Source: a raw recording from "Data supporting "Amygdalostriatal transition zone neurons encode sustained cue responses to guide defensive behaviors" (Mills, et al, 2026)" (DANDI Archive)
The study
The authors image calcium in Drd1a- or Drd2-expressing neurons of the amygdalostriatal transition zone (ASt), between the amygdala and the tail of the striatum, in freely moving mice. The tasks are a reward-tone/shock-tone task, with unpaired controls, and contextual fear conditioning. They ask how these neurons represent threat and reward cues and how this relates to defensive behaviour.

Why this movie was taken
It is one of many recordings, sampled without regard to content, covering both cell types, tasks and controls. Male Drd1a-Cre mouse K010 is in the conditioned context on day 4. One-photon head-mounted Miniscope; the calcium indicator (unnamed) brightens when a neuron is active. Left: fluorescence, mostly out-of-focus glow. Right: local change from each pixel's baseline (30th percentile in this clip), smoothed, with diffuse background subtracted; active cells are bright spots, and paired light and dark edges are residual motion. A steadily active cell may not stand out on the right. Authors' motion-corrected movie; 5 raw frames averaged per frame, about 0.34 s apart, 59.57 s in all, starting 888 s into the recording. No stimuli are logged and behaviour is not shown. Scale not recorded; contrast is specific to this movie.

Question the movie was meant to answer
Which Drd1a neurons, if any, change activity in the conditioned context, when, and for how long?

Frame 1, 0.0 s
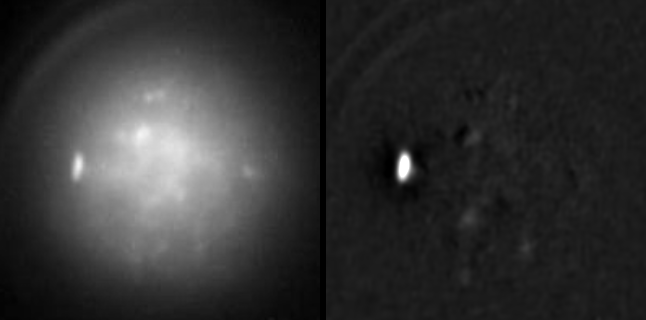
The cells here are Drd1a-expressing neurons of the ASt, the strip where the tail of the striatum meets the amygdala. In striatal tissue most such cells are GABAergic spiny projection neurons. They are known to rest at a hyperpolarised potential and fire only when many excitatory inputs converge, while dopamine acting through D1 receptors and cAMP makes them easier to drive. Spikes open voltage-gated calcium channels, and the indicator brightens as calcium enters, then dims over a second or so as calcium is cleared. The mouse is back in a context it was conditioned in, so the question is whether the remembered setting alone recruits these neurons, and whether briefly or persistently.

At this moment activity is very sparse. One neuron near the edge of the field stands far above its own baseline, so it has probably just fired a burst or is still firing; its narrow, elongated outline may come partly from lens aberration there. A few cells elsewhere are faintly raised, which could be weak firing, decaying calcium or out-of-focus activity. Several cells that glow in the raw fluorescence barely differ from baseline, so they are either quiet with high resting fluorescence or steadily active. The paired light and dark patch beside the brightest of these suggests residual motion.

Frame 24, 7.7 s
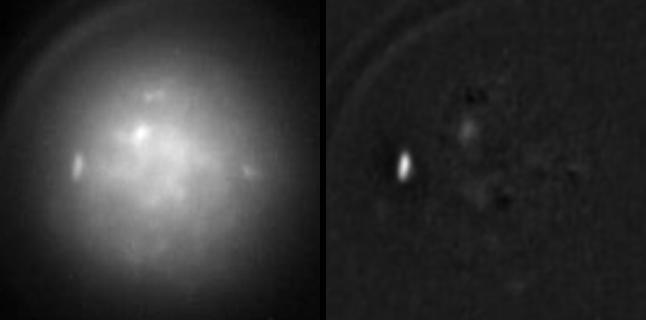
Two Drd1a neurons show different time courses. The neuron near the edge of the field dims gradually but stays well above baseline throughout. Its fall is smooth, with no new rise, and follows a single exponential with a time constant near 11 s. One burst cleared in a second or so would not last this long, so the cell is either still firing at a steadily falling rate or clearing its calcium unusually slowly. The even curve shows no separate bursts and does not decide between these.

The bright central neuron fires a separate burst between 4.0 and 5.0 s. Its raw fluorescence jumps, then fades to a weak residue by 7.7 s, as expected when calcium entry stops and calcium is pumped out. It therefore was not at its ceiling earlier, and its bright resting glow hid a cell able to respond. The edge neuron does not rise with it, so nothing here suggests shared drive to both.

The cells faintly raised at the start fade within about 3 s. Weak patches accompanying the central burst are ambiguous, because the lens rim also shifts then, suggesting movement.

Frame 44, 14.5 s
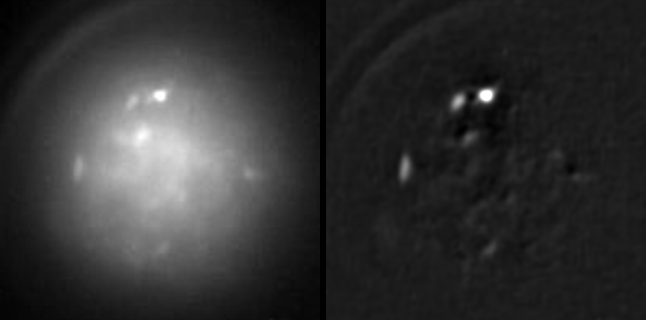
A small cluster of Drd1a neurons becomes active, with each cell on its own schedule. From about 9.4 s a neuron near the central one fires a strong burst. Its calcium mostly clears by 13.5 s, with a time constant near 1.7 s, and it bursts again by 14.5 s. The central neuron follows the first burst within about a second, is highest near 10.8 s, then fades, and it does not join the second. A third neighbour appears by 11.1 s, dips, then climbs to a higher peak at 14.5 s, so it is probably firing repeatedly. A neuron low in the field also brightens weakly between about 9 and 11 s and again at 14.5 s. The cells may share some excitatory input, with each reaching threshold separately, but chance overlap is possible. The rim shifts around both bursts, most at 10.4 to 10.8 s, but raw brightening in place that outlasts the shift argues for real calcium entry.

The edge neuron is still fading at 14.5 s along the same slow curve, without steps. That suits one slow clearance process at least as well as tapering firing.

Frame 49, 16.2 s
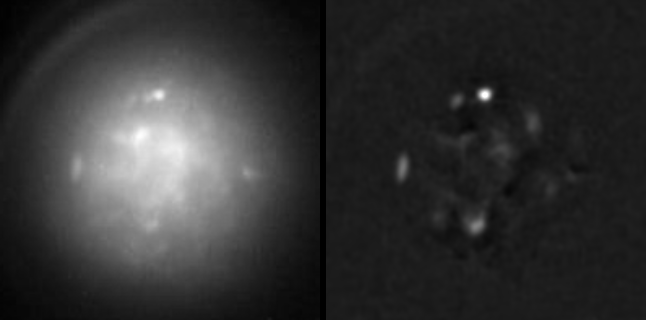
The Drd1a population moves from a few strongly active cells to a broader, weaker recruitment. The two upper neighbours dim together after their bursts, with no new rise, so calcium is probably being cleared faster than it enters. The third neighbour has lost about two thirds of its signal by 16.2 s, while the stronger burster remains far above baseline. The edge neuron stays raised with only a slight further decline.

A diffuse patch beside the central neuron brightens first, from about 15.5 s. A lower neuron then begins to rise at 15.8 s and is clearly brighter at 16.2 s, when weaker patches appear on both sides of the field. The central glow also rises in the raw fluorescence, so out-of-focus cells or neuropil probably contribute. The rim is quiet, but paired edges within the tissue show a small residual displacement or focus shift, so the diffuse patches are less secure than the compact lower neuron. Because spiny projection neurons inhibit one another, a near-synchronous rise would more likely reflect shared excitatory input than mutual excitation. Whether the context or a movement drives it is unknown.

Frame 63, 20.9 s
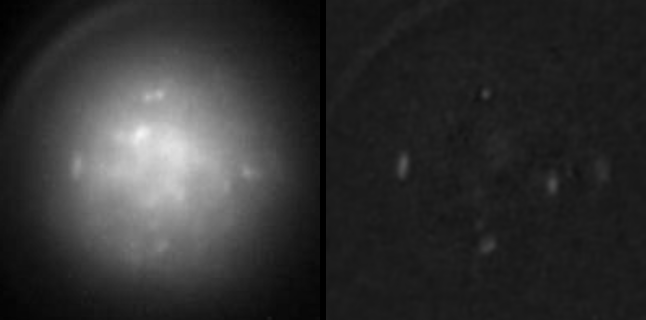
The broader recruitment proves brief, and the Drd1a population falls back to sparse, staggered firing. The lower neuron and the patch to the upper right peak between 16.5 and 16.8 s, while a neuron on the right, barely raised at 16.2 s, climbs to its maximum near 17.5 s. Similar input may therefore have brought these cells to threshold at slightly different times. No rise is sustained: the lower neuron is almost at baseline by 20.2 s, and the central glow fades too. The right-hand neuron dims more slowly, perhaps from some continued firing. The strong upper burster fades smoothly without a new burst.

Two further cells then rise alone, a blurred one at the far right by 19.2 s and one just below the lower neuron, which peaks weakly near 20.5 s and is already dimming at 20.9 s. The latter is probably the low cell that brightened near 10 and 14.5 s. Both lower cells are visible at 20.2 s, so this is a second neuron, not a displaced first. The rim hardly moves by then, and these signals stay in place. The edge neuron remains raised, the only cell persistently so since the start.

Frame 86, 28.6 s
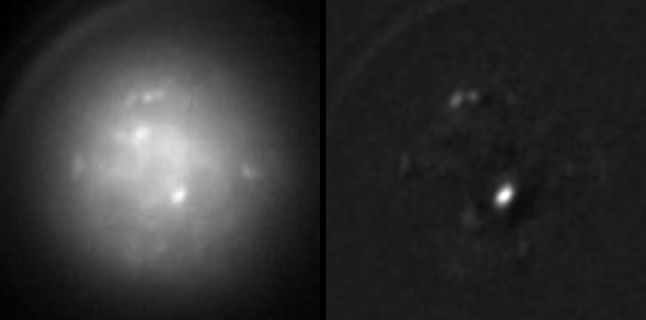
Drd1a activity drops almost to silence and then returns, largely in different neurons. At 22.2 s little stands out beyond the edge neuron and a fading right-hand cell. A neuron in the upper cluster, just beside the one still dimming at 20.9 s, and a third lower neuron then rise almost together, between about 22.5 and 22.9 s. Their onsets are close enough to fit shared input, though two cells could coincide by chance. Thin lines run outward from the upper burster on both sides, appear with its burst and fade by about 24 s while the rim and tissue stay still. They are therefore more likely calcium-filled dendrites than motion edges. Both bursters decay over several seconds, while the far-right cell rises again, peaks near 24.9 s and is gone by 28.6 s.

A neuron below the central glow climbs from about 24.6 s to 27.6 s and remains bright at 28.6 s. That long rise suggests repeated spiking under sustained input. A further upper neighbour appears at 25.9 s, dims, then returns at 28.6 s. The edge neuron is now nearly at baseline, so its activity was a very slow decline rather than a permanent state. These later onsets are staggered, so no single trigger explains the whole interval.

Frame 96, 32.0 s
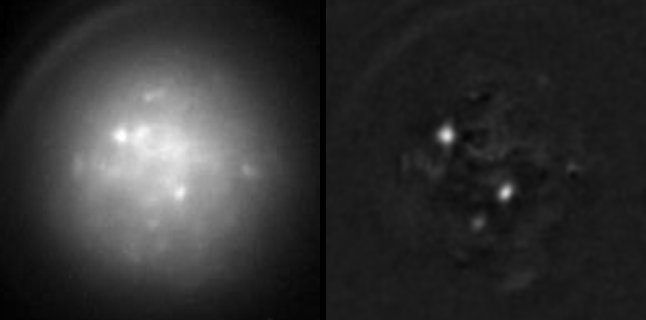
The Drd1a neurons keep handing activity from cell to cell, with new bursts starting while older ones wind down. The neuron below the central glow passes its peak and dims gradually, still standing well above baseline at 32.0 s. No new rise interrupts the decline, so its firing has probably slowed; some continuing spikes would explain why it fades more slowly than the short bursts, though a large calcium load is also possible. The two upper neurons fade together to near baseline by about 31 s.

The lower neuron that fired near 16.5 s, just below the dimming cell, bursts again from about 30.0 s, peaks near 30.6 s and then decays, as expected for a short burst. It can therefore be recruited again after some 14 s of quiet. Between 31.3 and 32.0 s a neuron beside the bright central one fires strongly. Paired edges nearby indicate movement or a focus shift then, but the central cell remains visible separately in the raw fluorescence, so this is a second neuron and not a displaced first. The onsets, over a second apart, again argue against one common trigger.

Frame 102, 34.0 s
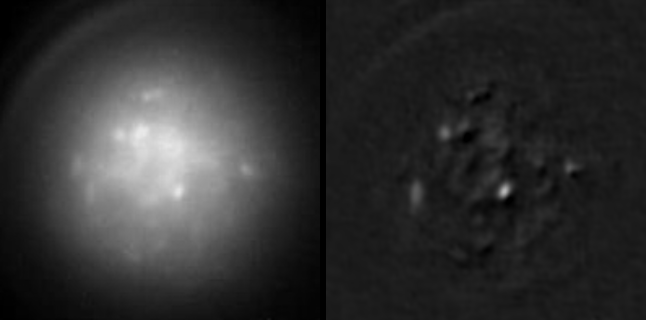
The neuron beside the bright central one finishes a single brief burst. Its calcium peaks near 32.3 s, then falls smoothly to a weak residue by 34.0 s in both the raw and baseline-corrected signals, so entry has probably stopped and pumps and buffers are clearing it. The neuron below the central glow also keeps falling, but loses only about a third of its remaining signal over the same time, against about four fifths in the burster. Continued firing at a falling rate could explain the difference, but so could slower clearance, because buffering and indicator level can differ between cells.

The lower neighbour returns nearly to baseline by about 33.3 s. An elongated cell toward the edge then rises at 33.7 s and brightens by 34.0 s, also in the raw fluorescence. The original edge neuron is still faintly visible beside it in the raw image and does not brighten, so this is a different cell. Paired edges strengthen meanwhile, so the weak central and right-hand signals may be movement rather than firing.

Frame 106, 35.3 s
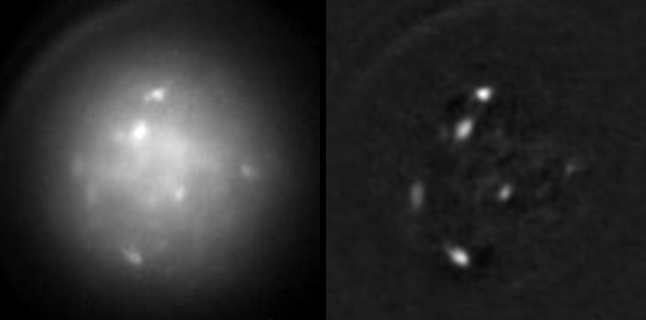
Three well-separated Drd1a neurons fire in quick succession, the tightest strong recruitment so far. The bright central neuron rises first, from 34.3 s, and is near its peak by 34.7 to 35.0 s. A neuron low in the field follows at 34.7 s, and one at the top at 35.0 s; by 35.3 s the low one is near its peak and the top one is still brightening, so calcium is probably still entering there. All three also brighten in place in the raw fluorescence. Onsets within about 0.7 s fit shared excitatory input reaching threshold at different times, though chance overlap remains possible.

The paired edges subside as these cells rise, and the rim hardly moves, so displacement does not explain the bursts. Movement just beforehand could be linked to the drive, but behaviour is not shown. The right-hand signal weakens with those edges, supporting a motion contribution.

Recruitment is selective. The elongated edge cell peaks slightly earlier, near 34.3 s, and begins to dim; the central cell's neighbour loses its residue. The neuron below the central glow pauses in its decline, with at most a slight rise at 34.7 s that could be a few extra spikes.

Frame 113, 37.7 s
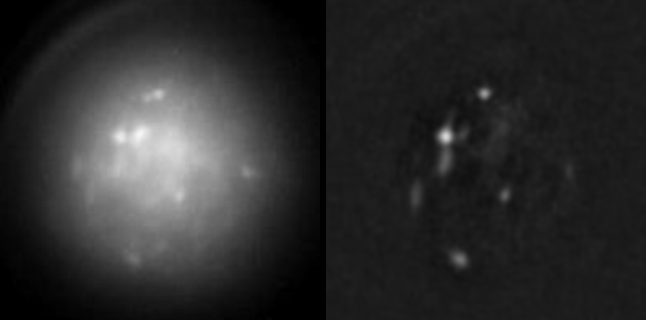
The joint recruitment breaks up as each Drd1a neuron stops on its own schedule, and firing passes to another cell. The central neuron, first to rise, is also first to fade and is only a weak residue by 37.0 s. The top neuron peaks near 35.7 s and the low one slightly earlier; both then decline smoothly but remain above baseline, so clearance now probably outpaces calcium entry. A small neuron on the central cell's other side appears only briefly, around 36.0 s.

After 36.3 s the central cell's neighbour brightens, reaching a strong signal by 37.4 s and nearly holding it at 37.7 s. It is probably the cell that burst near 32 s, so a neuron can be re-recruited within about 5 s. Elongated structures above and below it brighten too. They could be its calcium-filled dendrites, but neither showed during its equally bright burst near 32 s, so either the dendrites fill only in some bursts or a separate out-of-focus cell or process is active. The lower one persists after the rim quietens, arguing against motion smear. The neuron below the central glow and the elongated edge cell keep fading slowly.

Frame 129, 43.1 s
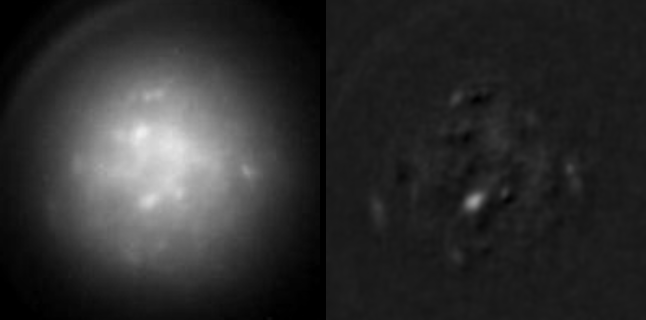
The Drd1a population runs down almost to silence, then hands activity to a largely different set of cells. Until about 40.4 s every cell from the last recruitment dims without a new burst. The central cell's neighbour loses most of its calcium within 2 to 3 s. The structure below it fades roughly in step, but the one above vanishes by about 38 s, while the cell body is still bright, so whether these are its own dendrites or a separate out-of-focus cell stays open.

Weak rises follow from 40.4 s in an upper-right neuron, which peaks near 41.1 s and is probably the patch that rose near 16.5 s, and then in a blurred cell far out at the edge, which peaks near 41.7 s. That edge cell is visible at the same time as the fading elongated one, so they are two neurons. A neighbour of the top neuron peaks near 42.4 s, as the upper-right cell fades.

By 43.1 s a lower central neuron fires strongly. Paired edges show movement then, but its raw fluorescence also jumps, and no equally bright cell was there to be displaced. A faint patch just below it earlier is probably a separate cell. The weak right-hand signals remain ambiguous.

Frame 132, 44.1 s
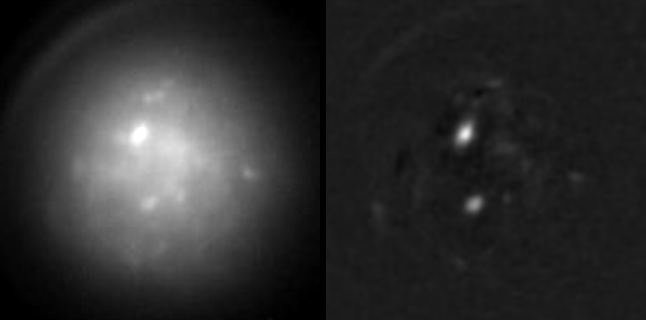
Activity passes from one Drd1a neuron to another, with the second starting while the first is still loaded with calcium. The lower central neuron peaks at about 43.4 s and then dims, clearly by 44.1 s, so its burst was short and clearance now outpaces calcium entry. The bright central neuron is near baseline at 43.4 s, begins to rise by 43.8 s and is strongly lit at 44.1 s, in place and in the raw fluorescence too. That steep climb within about 0.7 s suggests a burst of spikes, still in progress or only just over. It probably fired near 35 s too, so it can be recruited repeatedly, with quiet gaps of several seconds.

The lower cell fades as the central one rises. Lateral inhibition could contribute, but separately timed excitatory input would look the same. Paired edges weaken before the central rise, which argues against displacement. The right-hand signals weaken with them, so motion probably contributed there.

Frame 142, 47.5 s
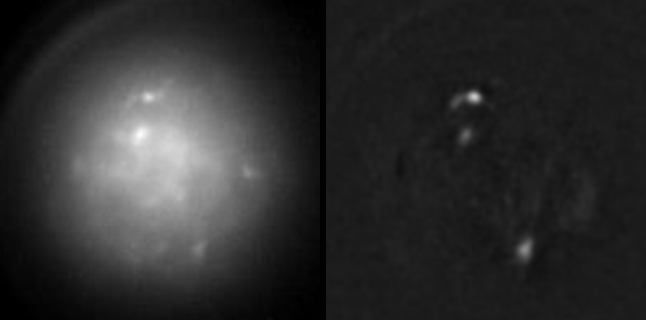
The two overlapping bursts end, and after a lull the Drd1a population recruits a different set of cells. The central neuron peaks near 44.8 s, then dims without a new rise and is weak by 47.5 s. The lower central cell, which fired first, is almost at baseline by 46.4 s. Each clears over about 3 s, as expected when spiking stops and calcium is pumped out.

An upper neuron then fires between 45.8 and 46.4 s, peaks near 46.8 s and starts to dim. A dark edge beside it suggests slight movement, but its raw fluorescence also brightens. The thin line on one flank could be a dendrite, since a line lay in the same place during this cell's burst near 23 s. The curved structure on the other brightens as the cell body dims, so it is more likely a neighbouring neuron, though a process remains possible.

A neuron low in the field is barely raised at 46.8 s but strong by 47.5 s. It and the upper neuron also rose within half a second of each other near 23 s. The repeat hints at some common input, but two coincidences could be chance. The broad, weak glow on the right from 46.4 s may be out-of-focus cells or neuropil.

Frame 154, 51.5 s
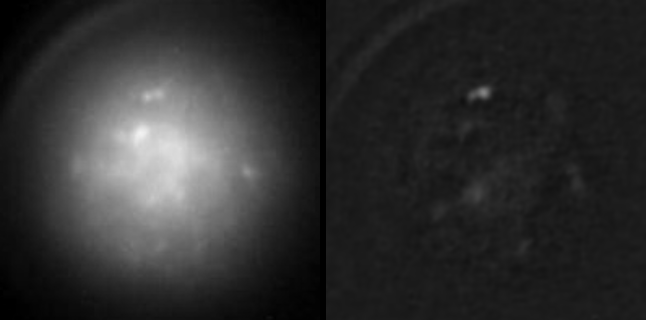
The Drd1a population winds down again, then a new burst starts in the upper cluster. The low neuron peaks near 47.8 s, then fades to a weak residue by 51.5 s, and the central neuron loses most of what it had left. Both falls are smooth, so clearance probably outpaces calcium entry. The curved structure beside the upper neuron peaks near 47.8 s, dips, rises to a second, higher peak near 49.1 to 49.5 s and is nearly gone by 50.8 s, while the upper cell dims steadily throughout. Two rises absent from the cell body strengthen the case for a neighbouring neuron rather than a process.

By 51.5 s a cell on the upper neuron's other side lights up. Both are separately visible in the raw fluorescence, so this is probably another neuron firing, not the first displaced. A blurred upper-right cell peaks weakly near 49.5 s and a right-hand one near 50.8 s. The rim shifts slightly from about 50.1 s, so the right-hand signal and the late diffuse central patches could reflect movement or a focus change.

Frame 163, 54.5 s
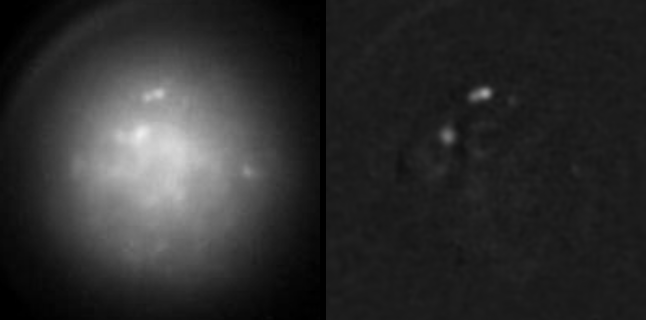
One Drd1a neuron of the adjacent upper pair dominates this interval with a strong burst, and firing then passes to a cell beside the bright central neuron. The upper cell climbs steeply by 51.8 s and is near its peak at 52.5 s, also brightening in place in the raw fluorescence. It then declines smoothly to a moderate signal by 54.5 s, so spiking has probably slowed or stopped while calcium is cleared. Its partner does not share the burst, but rises modestly between 53.8 and 54.5 s. That could be a small burst of its own, although background subtraction beside so bright a cell may have hidden it earlier.

The cell beside the central neuron appears between 53.8 and 54.5 s. A dark edge next to it and a change at the rim suggest some movement, but its compact shape favours real firing. The central neuron does not join it. The diffuse central patch fades gradually, as does the rim signal, so its origin remains unresolved.

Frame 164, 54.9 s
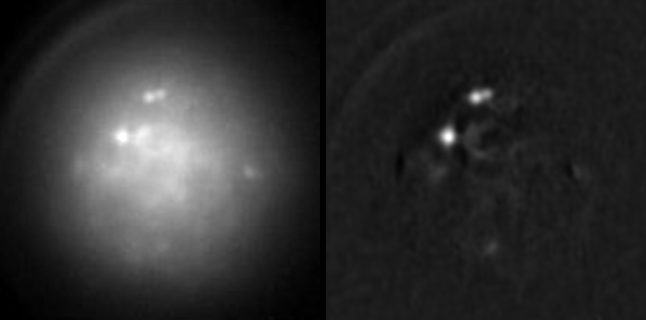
Two Drd1a neurons fire together while a third winds down. The cell beside the bright central neuron climbs steeply to become the strongest signal in the field, and its raw fluorescence jumps as well, so calcium is probably still entering during a burst of spikes. In the upper pair, the partner now overtakes its neighbour, which keeps dimming. This settles the earlier doubt: the partner is firing a burst of its own, rather than being unmasked as the other fades.

The two rises overlap within a few tenths of a second, which fits shared excitatory input, though chance is possible. The paired edges and rim strengthen, so the animal or the focus probably moved. Displacement cannot explain the bursts, since both upper cells and the central neuron remain separately visible. The curved glow around the central neuron and the weak right-hand signal are less secure. A low neuron is faintly raised, too weakly to call a burst yet.

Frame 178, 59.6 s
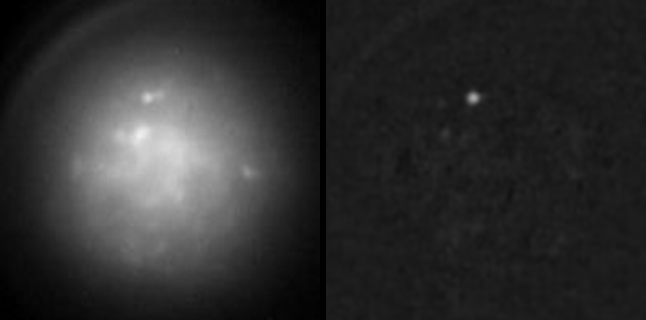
The Drd1a neurons reach one of their tightest joint recruitments, then fall almost silent. By 55.5 s four cells are strongly active together: the upper partner, the central neuron, its neighbour and the low neuron, whose faint rise at 54.9 s was therefore the start of a burst. Their raw fluorescence brightens in place and outlasts the rim shift, the largest of the minute, so displacement cannot explain these signals. The central neuron's bursts near 5 and 10.5 s also came with large rim shifts, but those near 35 and 44 s did not, so movement may accompany its drive only at times.

Firing soon stops in most cells. The central neuron and its neighbour fade in parallel to weak residues by 58.9 s, and the low cell disappears, so calcium clearance now dominates. The curved structure beside the upper neuron, probably the cell seen near 49 s, rises separately by 56.5 s and is gone by the end. The upper partner fades most slowly, perhaps from tapering firing.

Across the minute, activity is sparse, mostly lasting seconds, with some neurons recruited repeatedly. Onsets coincide about as often as independently timed cells would, so shared input is not established. Without behaviour or a neutral-context comparison, the movie cannot show that the remembered context drives it.

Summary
Drd1a neurons of the ASt, probably spiny projection neurons, are known to rest hyperpolarised and fire when convergent excitation brings them to threshold (striatum: PMC11057506). Spikes admit calcium, and clearance then dims the indicator. In this minute most neurons fired separate bursts that decayed with time constants of about 1 to 4 s, while activity passed among different cells. One edge neuron was the exception: strongly raised at 0 s, it declined with a time constant near 11 s to near baseline by 28.6 s.

A weak, diffuse rise at 15.5 to 16.8 s included real firing in compact neurons, but its diffuse part may have been neuropil, out-of-focus cells or a focus shift. Closer recruitments came at 34.3 to 35.3 s, when three separated neurons rose, and at 54.5 to 55.5 s, when four became strongly active. Otherwise firing was mostly staggered, with near-silence around 22 s and 40 s. Across the minute, onsets overlapped no more than expected for independently timed cells. The central neuron burst repeatedly, near 5, 10.5, 35, 44 and 55 s. By 59.6 s only one upper neuron remained clearly active.

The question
The movie answers this partly. It shows clearly that a sparse subset of Drd1a neurons changes activity, mostly in bursts lasting seconds. The edge neuron's long signal is visible at 0.0 and 20.9 s; 35.3 s shows joint recruitment, 47.5 s a different active set, and 59.6 s the return to near-silence. Calcium decay outlasts spiking, so firing durations are upper estimates, and a steadily active cell could be missed. The movie cannot show whether the conditioned context caused any of this: there is no neutral context, pre-conditioning session, behaviour or context-entry moment for this mouse, and recording had already run for 888 s. A clip from another Drd1a mouse in an unconditioned context also shows sparse, seconds-long bursts passing among cells, so this pattern alone does not mark the conditioned context; differences in expression and field prevent comparing rates.

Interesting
1. The edge neuron declined over more than 20 s, while other cells cleared within seconds. A single exponential without steps describes the fall, so slow calcium handling, as in an overloaded or unhealthy cell, is at least as likely as tapering firing. Confidence is high for the slow time course, low for its cause. Cell-attached recording with imaging, and following the cell across sessions, would test this.

2. The three largest rim shifts, near 5, 10.5 and 55 s, each came within about half a second of a central-neuron burst, so movement or arousal may help drive that cell. Confidence is low: it also fired near 35 and 44 s with little rim shift, three coincidences are few, and motion can contaminate signals, although the bursts outlasted the shifts. Accelerometry, synchronised video and a calcium-independent reference channel, with shuffled event times, would test it.

3. The adjacent upper neurons burst separately: one near 10, 14.5, 35 and 52 s, its partner near 23, 47 and 55 s. They may receive different inputs or inhibit each other, or seven events may simply not have coincided. Confidence is moderate for separate timing, low for mechanism. Long-recording correlations, then paired slice recordings with GABA-A receptor blockade, would distinguish these.

